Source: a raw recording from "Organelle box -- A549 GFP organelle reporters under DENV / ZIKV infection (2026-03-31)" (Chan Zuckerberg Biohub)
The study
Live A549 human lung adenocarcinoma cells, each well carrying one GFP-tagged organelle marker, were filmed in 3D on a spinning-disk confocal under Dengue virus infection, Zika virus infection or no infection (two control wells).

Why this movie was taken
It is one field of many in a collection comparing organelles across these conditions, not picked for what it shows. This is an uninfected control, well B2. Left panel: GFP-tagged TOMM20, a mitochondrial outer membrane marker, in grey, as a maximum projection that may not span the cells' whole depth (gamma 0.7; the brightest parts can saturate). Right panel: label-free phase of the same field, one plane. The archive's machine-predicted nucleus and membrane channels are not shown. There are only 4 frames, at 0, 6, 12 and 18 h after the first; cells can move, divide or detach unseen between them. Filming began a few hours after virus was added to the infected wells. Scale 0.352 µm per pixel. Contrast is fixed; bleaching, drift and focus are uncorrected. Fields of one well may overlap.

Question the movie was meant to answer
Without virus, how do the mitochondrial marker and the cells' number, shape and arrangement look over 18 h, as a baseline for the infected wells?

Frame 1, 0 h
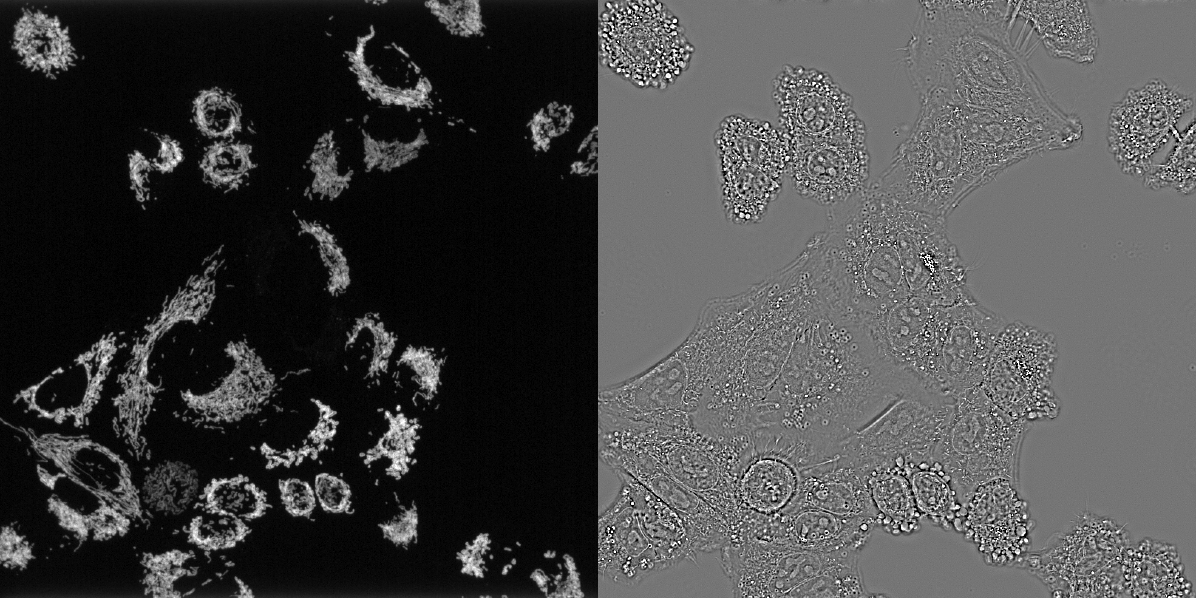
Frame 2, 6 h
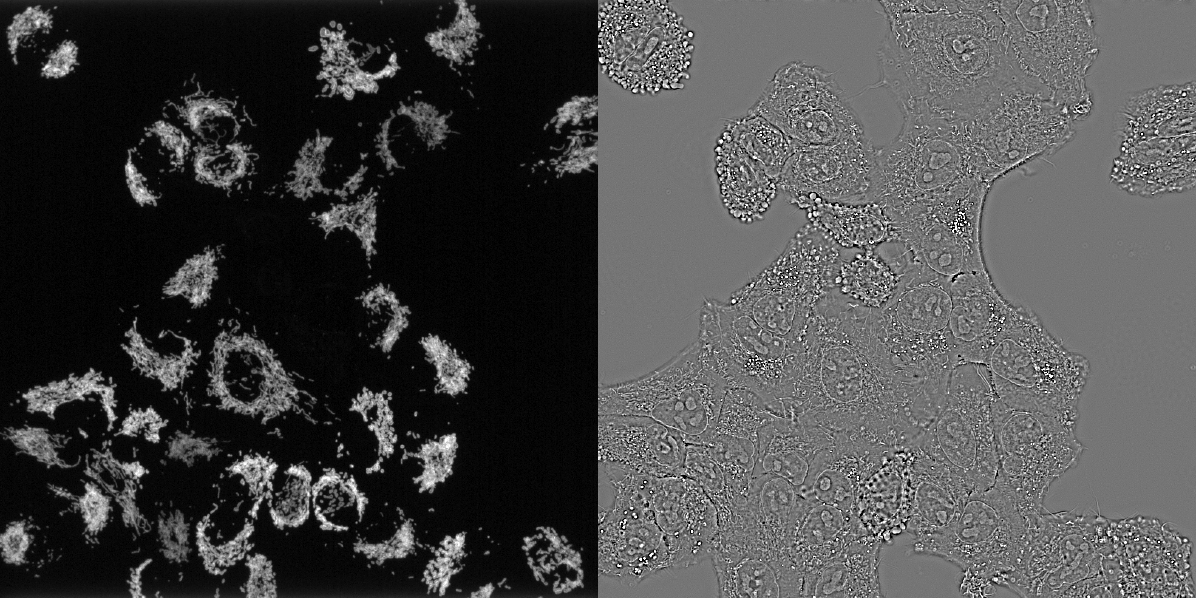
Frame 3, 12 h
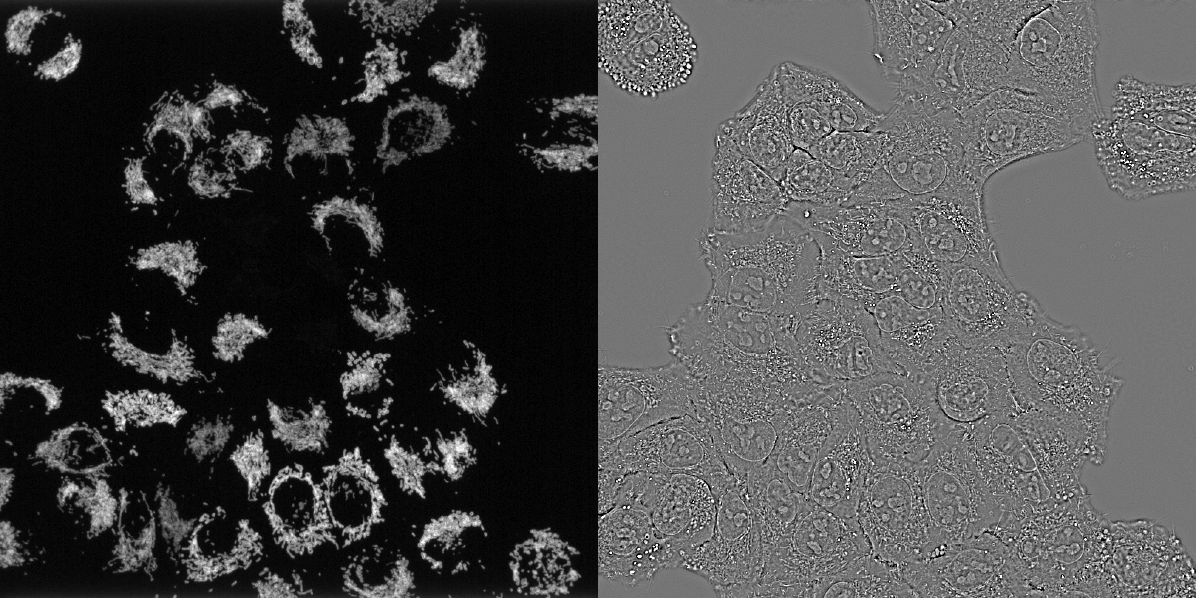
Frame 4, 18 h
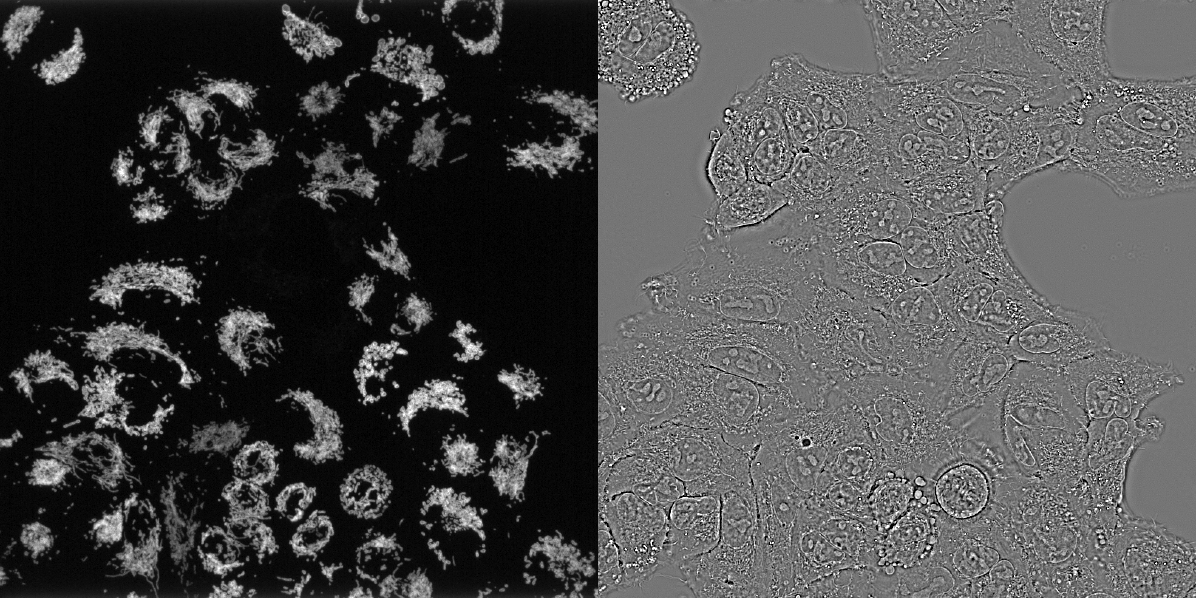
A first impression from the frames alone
Bright-rimmed, dark-centred mitochondria persist in single cells while neighbours keep tubules. Frames: a flat cell at 6 h carries round mitochondria, some about 2 µm across, with bright outlines and dark centres. Similar ones lie at two neighbouring network margins at 12 h and are conspicuous in two cells at 18 h, while adjacent cells keep tubules. Knowledge: an outer-membrane marker outlines swollen, cup-shaped or ring mitochondria as hollow profiles. Inference: the state is cell-specific and long-lived, perhaps inherited. Swelling, light stress or excess GFP-TOMM20 could each cause it, and persistence in spread, attached cells argues against a simple death intermediate.

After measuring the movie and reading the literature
Swollen mitochondria in a few cells: known in A549
A few uninfected A549 lung cancer cells in this field show some ballooned, bright-rimmed mitochondria about 2.5-3.5 µm across beside ordinary thread-like ones, a feature already described in this cell line under normal culture.

What cannot be tested comes first: no cell can be followed across the six-hour gaps, and there is no z-stack, matrix, mtDNA or potential marker. Persistence in one cell, inheritance and cause are therefore untested.

What is seen is modest and real. In this uninfected field a few cells at the top of the island carry ballooned mitochondria. TOMM20 lies in the outer membrane, so a swollen organelle shows a bright rim around a dimmer middle. Of 11 hand-picked bodies, 6 are clearly hollow and large: 1 of 5 at 6 h, 1 of 2 at 12 h, 4 of 4 at 18 h. Four of the five 6 h bodies miss the criterion, two being large but barely dimmer in the middle. Ordinary detached fragments are 1.2-1.3 µm wide. The cells are mixed, with tubules beside bulbs. A rimmed oval at 0 h is suggestive but unsizable. That two cells are affected at 12 and 18 h is by eye; only one was cleanly measured at each time.

Could projection make this? A model of blur and maximum projection says a closed shell of radius 1.2 µm reproduces the free 18 h ring (rim 2.0, outer 2.9 µm, centre 0.52-0.55 predicted, 0.59 seen). Donuts give 0.32 or less. A cup fits too. Mesh loops do explain many other apparent rings. Saturation is negligible, and no averaging is described.

One of five other movies has one clear bulb; the rest show none convincing by eye. Three detectors failed their positive controls, and neither they nor fragment widths showed an excess in the main movie. I give no rate and no comparison with infection.

The nearest paper opened, PMC7993880, already reports Tom20-outlined swollen mito-bulbs beside tubules in ordinary A549 cells, stable for over 4 h live and commoner with time after seeding. I give this explanation about 75%. Depolarised cup-shaped spheroids (PMC5762872) are not excluded. A simple tag-level effect is unlikely: affected masses rank from the 13th to the 73rd percentile of brightness. Light dose is untested. Dying cells are unlikely given flat cells with visible nuclei.

The record reports nothing on this and no source paper was found. Nothing new is established; sharing by daughters rests on one putative family. For baseline use, occasional bulbs occur without virus in 2 of the 4 uninfected fields viewed, so a bulb alone is not evidence of infection.

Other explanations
1. Indented or cup-shaped spheroids, as after loss of membrane potential (about 15%). For: the cup model fits too; PMC5762872 shows that ring profiles are mostly indented spheroids. Against: there an acute uncoupler effect; here tubules remain in the same cells. Not excluded.
2. Light or excess GFP-TOMM20 as the cause (about 10%; could add to the best explanation). Tag level: affected masses rank at the 73rd percentile of median brightness at 6 h (3 of 15 brighter), 57th and 13th at 12 h, 58th and 33rd at 18 h. Affected cells are thus not the brightest, which speaks against a simple expression effect, though the 6 h cell is above average and masses may hold several cells. Light: untested, no dose control, and clear hollow profiles are more frequent among later picks (1/5, 1/2, 4/4), which light, time in culture or pick choice could give.
3. Overlapping loops in projection (under 5% for free bodies, likely for many other 'rings').
4. Dying cells (under 5%): cells are flat with nuclei and nucleoli visible in phase; no death marker.

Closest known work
Nearest: PMC7993880 (opened, passages read). A549 cells under ordinary culture contain swollen Tom20-outlined mitochondria among tubular ones, followed live for over 4 h at 5 min intervals with matrix GFP; authors think they persist longer. Same: cell line, shape, size range, mixture, no treatment. Differs: fixed Tom20 or matrix GFP, not live GFP-TOMM20; 4 h tracked, not 18 h at 6 h steps. Left as new: nothing established; only possible sharing by daughter cells, which I did not find in the passages read and cannot test here.
PMC5762872 (opened, passages read): uncoupler-treated mitochondria become indented spheroids that look like rings. Same: ring profile. Differs: acute drug.
PMC10638388 (abstract opening only): mito-bulb-like structures in cisplatin-treated oral cancer cells.
PMC11853634 (abstract opening only): pearl-necklace mitochondria caused by phototoxicity in fibroblasts.

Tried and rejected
Ring detector: picks mesh holes in every movie (10-18 per 10,000 mitochondrial px) and misses visible bulbs. By this measure the main movie is barely different from the others, but it fails its positive control. Shell-template correlation: finds the free 18 h bulb at (375,18), 0.81, and misses most attached ones. Counts above 0.6 in the main movie (5-12 per frame) are no higher than elsewhere (2-24), which does not support an excess here; not usable for rates. Free-edge detector: gallery mostly loops and clumps; recovers A2_3 (235,47) but few main-movie bulbs. First radial fits slid off centre for several picks; replaced by a check. Isolated-fragment width works only for detached mitochondria: objects of at least 2 µm number 0-2 per frame in the main movie and 0-3 in the others, so no excess there either. 0 h oval: line cuts run into the clump, no size obtained.

